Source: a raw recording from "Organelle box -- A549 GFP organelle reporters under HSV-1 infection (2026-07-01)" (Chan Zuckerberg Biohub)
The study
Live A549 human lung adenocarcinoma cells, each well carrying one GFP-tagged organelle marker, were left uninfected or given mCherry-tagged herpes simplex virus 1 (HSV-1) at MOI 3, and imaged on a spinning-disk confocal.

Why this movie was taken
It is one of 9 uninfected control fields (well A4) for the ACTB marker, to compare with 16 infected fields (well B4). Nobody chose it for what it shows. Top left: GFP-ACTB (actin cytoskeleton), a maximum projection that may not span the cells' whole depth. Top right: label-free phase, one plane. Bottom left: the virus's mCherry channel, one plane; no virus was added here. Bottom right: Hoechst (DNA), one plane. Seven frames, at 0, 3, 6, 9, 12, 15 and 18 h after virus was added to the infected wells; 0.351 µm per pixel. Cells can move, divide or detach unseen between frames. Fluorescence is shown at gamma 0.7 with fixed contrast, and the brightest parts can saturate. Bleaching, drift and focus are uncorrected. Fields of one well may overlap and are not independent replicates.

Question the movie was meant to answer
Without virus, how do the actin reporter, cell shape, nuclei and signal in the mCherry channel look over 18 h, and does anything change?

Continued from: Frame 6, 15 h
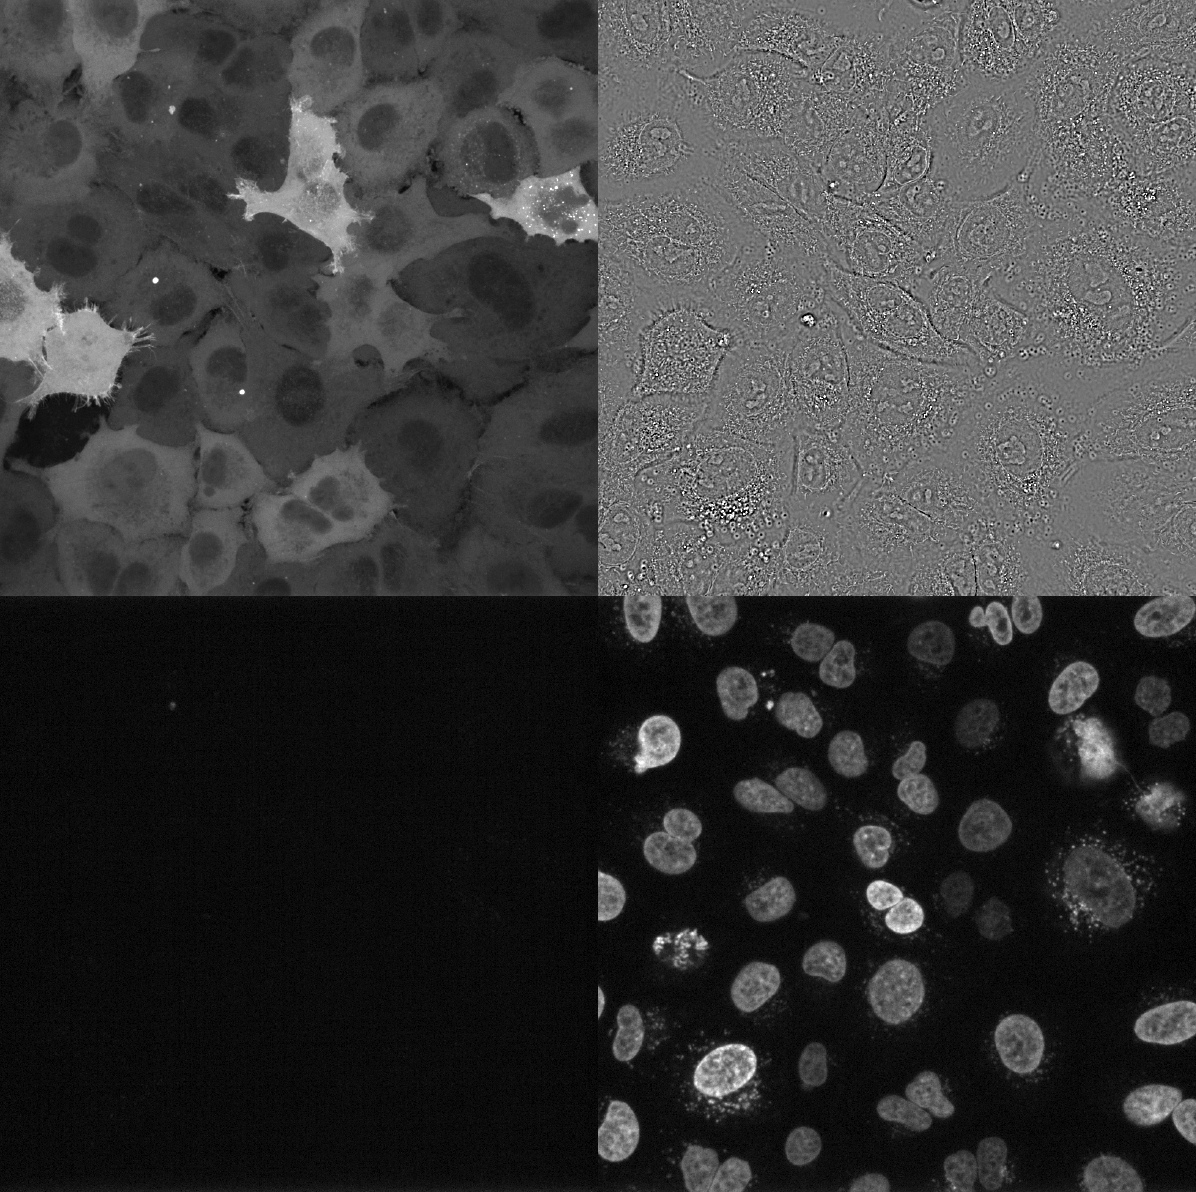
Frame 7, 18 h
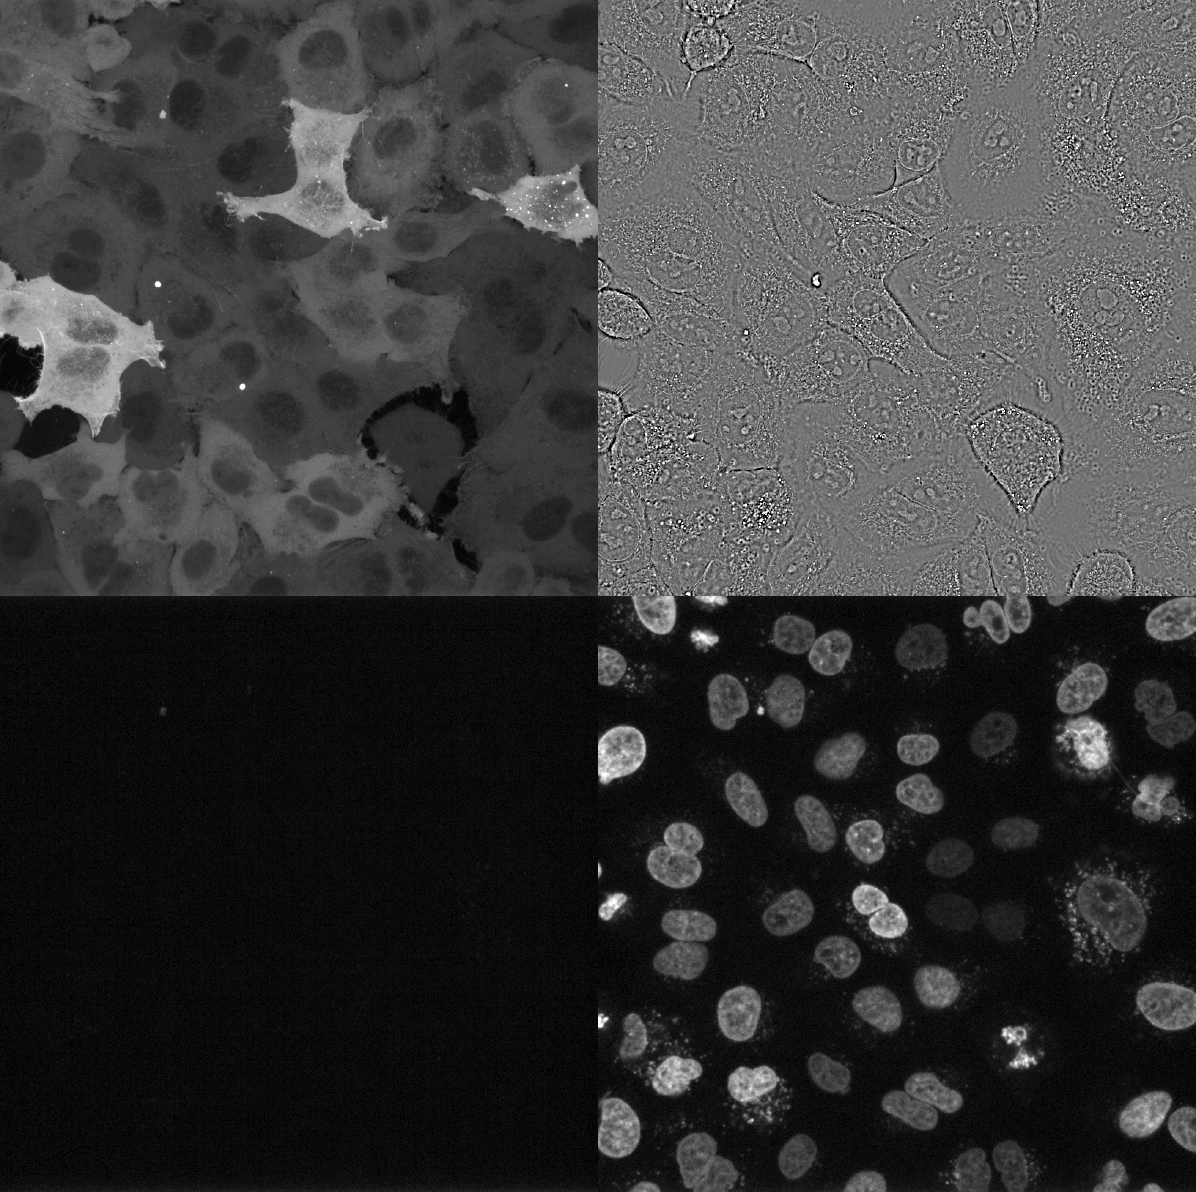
Proliferation now dominates this control, with several cells in mitosis at once. The 15 h prometaphase cell has finished: two interphase nuclei lie in its spread, bright footprint. Paired nuclei also replace the large Hoechst-bright nucleus at the lower left, the large central nucleus and one beside the giant cell, so three more cells probably divided unseen. The lower-left pair's lobed, lumpy chromatin suggests recent exit.

At the lower right, a flat interphase cell has contracted and become refractile around two jagged chromosome clumps. This is probably an incomplete prometaphase ring, though early anaphase or missegregation is possible in one plane. Its margin has pulled inward, leaving GFP-ACTB strands across bare substrate, probably retraction fibres, so the closed sheet reopens locally when cells round; a similar strand-crossed gap lies beside rounded cells at the left edge. One of those holds compact, plate-like chromatin consistent with metaphase. At the upper edge, a small rounded cell with condensed chromatin is joined by a narrow neck to a second one, cut off by the frame, where one interphase cell lay before; this is more likely telophase than two separate metaphases.

The cleft between the lower-central nuclei persists, favouring two closely apposed daughters over a binucleate cell. mCherry shows only its faint speck and perinuclear trace: without virus, cells divide and remodel actin without a virus-like signal.

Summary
A549 cells move by building actin filaments that push their margins outward, while adhesions and contractile cortex hold and retract them. GFP-ACTB joins both soluble and filamentous actin, so it fills the cytoplasm and strengthens at edges and spikes. From 0 to 6 h, separate islands spread, and open substrate fell from about 22% to 10% of the field. At 9 h, the lower-right lamella folded as neighbours met, and by 15 h the sheet was essentially closed. The dark patch that remains at the lower left is an almost GFP-negative cell.

Cells then showed the same actin system serving division. At 9 h, two cells rounded around condensed chromosomes; by 12 h each had become a spread pair with nuclei excluding GFP-ACTB. Another cell reached prometaphase at 15 h and had divided by 18 h, when several more were mitotic, one probably in telophase. One contracted so strongly that bare substrate reappeared, crossed by actin-containing strands, probably retraction fibres. Paired nuclei elsewhere imply unseen divisions. The giant cell stayed in interphase in every frame. A blebbing cell lost after 0 h and a probable apoptotic remnant at 6 h suggest some death.

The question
Without virus, cells spread, divide and become more crowded over 18 h; nuclei in view rise from roughly 40 to 60. GFP-ACTB stays diffuse with bright margins and varies greatly between cells, while its median over cell-covered area stays almost level; it changes locally during ruffling and mitosis. Nuclei are mostly interphase, with mitotic chromosomes at 9, 15 and 18 h. mCherry shows no virus-like signal. Its one speck also shows with GFP and Hoechst throughout, wanders and fades in mCherry, as autofluorescent debris could. Another uninfected field lacks even such a speck, whereas an infected field fills with mCherry from 9 h.

The movie answers this clearly for this field: 0 against 18 h shows the overall change, and 9 to 18 h the divisions. It answers only partly for the well, because a few fields cannot show its variation, and three-hour gaps hide mitoses and deaths. Filament amount is not measured.

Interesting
1. A thin Hoechst thread links the two lobed nuclei at the giant cell's border in every frame from 9 to 18 h. It could be a chromatin bridge from faulty segregation, which human cells can stabilise with actin patches (PMC12528419). The pair arose where a dumbbell-shaped body stood at 0 h and had nearly equal GFP at 3 h, as sisters would, though by 18 h their GFP differed about threefold. Confidence is moderate. Confocal stacks with lamin and BAF staining, plus denser imaging, would test it.

2. Two nuclei beside the giant cell are Hoechst-dim from the start, and by 18 h four dim nuclei lie there, at about a fifth to a half of the typical nuclear signal. Dimness may pass to daughters through dye efflux; A549 contains a Hoechst-low side population enriched in ABCG2 (PMC6000669). Focus, DNA content or dye dilution could also explain it, and typical nuclear Hoechst itself falls by about a third over the movie. Confidence is moderate for the pattern, low for the cause. An ABCG2 inhibitor and a fixed-cell DNA stain would separate these.

3. Two pairs of touching nuclei, one at the left and one near the centre, stay together in all seven frames while neighbours divide, without the sharp dark cleft seen between recent daughters such as the lower-central pair. They may be lasting binucleate or deeply lobed cells that cycle slowly. Confidence is low to moderate; a membrane marker and longer imaging would test it.

